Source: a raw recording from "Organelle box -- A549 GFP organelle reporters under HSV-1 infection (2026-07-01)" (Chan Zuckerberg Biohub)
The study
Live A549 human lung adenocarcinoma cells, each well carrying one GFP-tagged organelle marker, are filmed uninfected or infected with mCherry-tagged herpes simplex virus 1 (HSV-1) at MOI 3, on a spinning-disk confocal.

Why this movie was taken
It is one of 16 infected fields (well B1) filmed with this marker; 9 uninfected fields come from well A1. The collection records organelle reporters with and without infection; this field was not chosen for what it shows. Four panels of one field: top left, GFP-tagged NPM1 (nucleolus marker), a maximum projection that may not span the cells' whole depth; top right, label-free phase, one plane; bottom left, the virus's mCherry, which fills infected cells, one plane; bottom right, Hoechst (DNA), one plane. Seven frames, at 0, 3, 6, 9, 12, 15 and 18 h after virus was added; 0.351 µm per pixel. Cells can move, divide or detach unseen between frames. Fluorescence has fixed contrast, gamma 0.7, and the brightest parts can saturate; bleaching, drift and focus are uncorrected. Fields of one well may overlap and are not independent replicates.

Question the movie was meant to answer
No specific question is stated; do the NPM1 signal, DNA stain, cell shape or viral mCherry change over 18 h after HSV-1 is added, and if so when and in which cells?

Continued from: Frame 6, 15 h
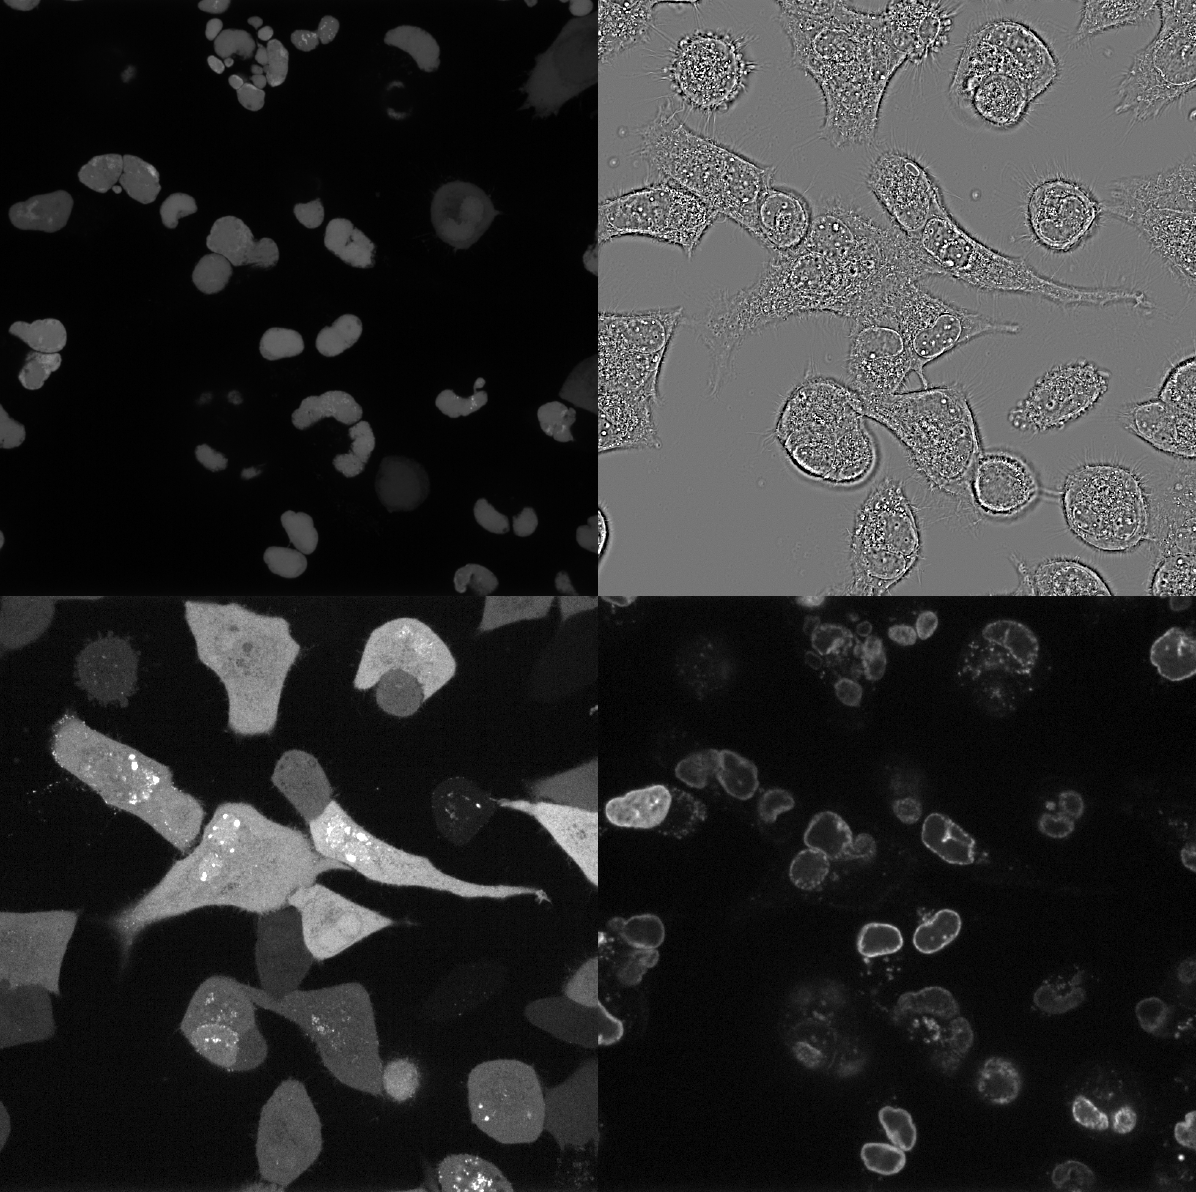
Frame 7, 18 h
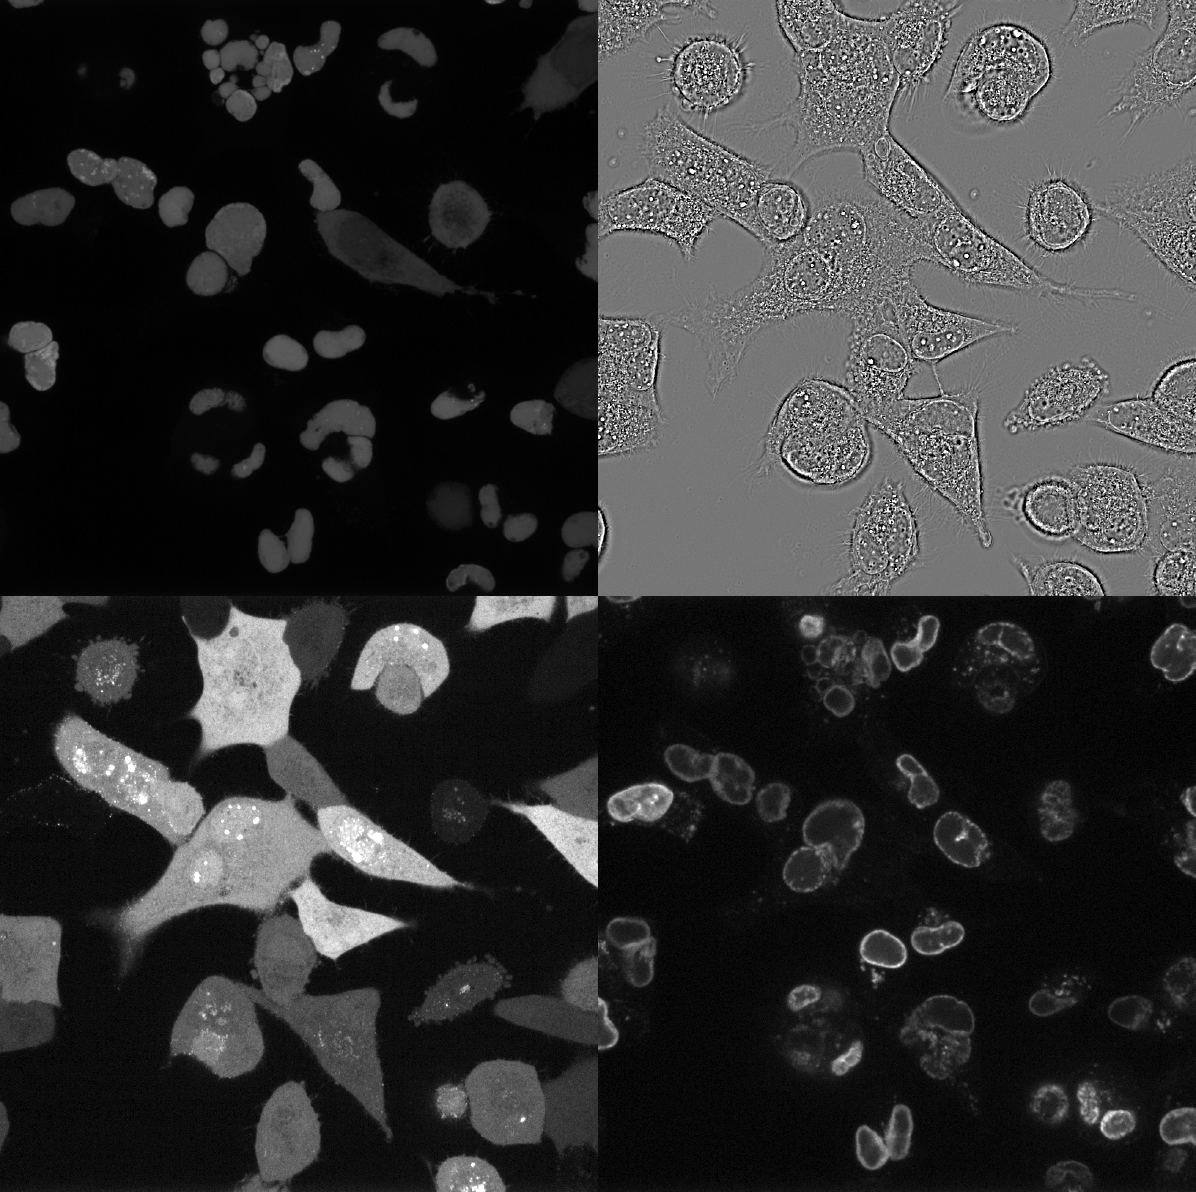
Nuclear confinement of NPM1 now fails in a heavily infected spread cell too. The spindle-shaped neighbour of the large two-nucleus cell kept NPM1 in its nucleus at 15 h; now NPM1 fills the cell into its tapering process, and its nucleus has dropped to about a quarter of its earlier NPM1 signal, below the cytoplasm, although Hoechst still outlines an interphase-like nucleus and the cell remains attached. In the rounded cell at right, nuclear contrast has also disappeared. Envelope leakage or import failure could cause this, from late infection or early death. An occasional uninfected cell also shows NPM1 throughout the cell at 18 h, so the pattern is not specific to virus; most strongly mCherry-positive cells still retain nuclear NPM1.

In the two-nucleus cell, the upper nucleus has swollen, with DNA still at its rim, probably as replication compartments expand. Its large mCherry puncta still lie within both nuclear outlines, and the spindle cell's cluster also overlies its nucleus, favouring intranuclear viral or reporter assemblies, though one plane cannot exclude perinuclear vesicles.

Reporter continues to rise in late cells, including the blebbing oval one, so infection remains asynchronous. The strongly Hoechst-stained nucleus has now lost nearly all nucleolar contrast with almost no mCherry. Uninfected nuclei stay compact to 18 h, so general nucleolar loss goes with infection.

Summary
HSV-1 replicates in the nucleus, which also houses NPM1, held in nucleoli by binding to rRNA and proteins. At 0 h NPM1 was concentrated in large nucleoli and no cell showed mCherry. By 3 h many nucleoli had loosened, still without clear reporter. At 6 h two spread cells clearly expressed mCherry, and some nuclei had uniform NPM1 with DNA at the rim, as expected if replication compartments displace chromatin. About half the nuclei lay in positive cells at 9 h and most by 12 h, at unequal levels, suggesting staggered infection. By 15–18 h rim-concentrated DNA and nucleoplasmic NPM1 were common. In a few cells NPM1 also spread through the cytoplasm although Hoechst outlines persisted, pointing to envelope leakage or failed import.

Cells had retracted widely by 6 h, before most expressed mCherry. Some later flattened or elongated again; one that blebbed at 6 h lived on and became positive. One nucleus broke into many bodies between 6 and 9 h, probably by failed mitosis, and later lay in a spread mCherry-positive cell.

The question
Largely answered: all four readouts change, and uninfected fields do not change this way. Nucleolar NPM1 contrast (bright nucleolar over nucleoplasmic signal, median nucleus) falls from about 4.4 at 0 h to 3.0 at 3 h, 1.9 at 9 h and 1.25 at 18 h; a second infected field repeats this, while three uninfected fields keep compact nucleoli, at 4.4–4.8 at 18 h. Uninfected cells stay spread and fill their gaps, without mCherry or general DNA displacement to the rim. At 9 h NPM1 is much smoother in mCherry-positive than in negative nuclei, and the cell beside the two-nucleus cell links reporter onset, NPM1 dispersal and DNA displacement between 6 and 9 h. NPM1 loss and retraction nevertheless begin before clear mCherry, so the reporter lags the first effects.

Infection is therefore the best explanation, and known HSV-1 dispersal of B23 through UL24 fits (PMC3019417). The mechanism is not tested here, each condition is one well, and three-hour gaps limit tracking and ordering.

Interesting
1. NPM1 leaves the nucleus at very different reporter levels: in the rounded cell at right and the upper right corner cell with little mCherry (15 h), a bright shrunken round cell (15 h) and the bright spindle cell (18 h). This could mean envelope damage, import failure or early death. The redistribution is clear, its cause unknown, and an occasional uninfected cell shows it too. Test with an NLS reporter, lamin imaging and a death dye, with faster sampling, counting cells in both wells.

2. Large mCherry puncta lie mostly within the nuclear outlines of the two-nucleus cell and its neighbour by 12 h, but among cytoplasmic Hoechst-positive granules in the lower two-nucleus cell. They may be two structures: viral or reporter assemblies in nuclei, and lysosome-like vesicles outside. I am moderately confident. Test with z-stacks, capsid and lysosome markers, and a replication inhibitor.

3. Near the top, a rounder, dimmer mCherry body sits in a notch of a brighter cell from 12 h, and brightens through 18 h. Its nucleus can be followed from a separate neighbour with compact nucleoli at 3–6 h, so these are probably two cells infected at different times. Whether one engulfs the other or merely presses into it is unclear. Test with membrane dye and z-stacks, counting such pairs in infected and uninfected wells.

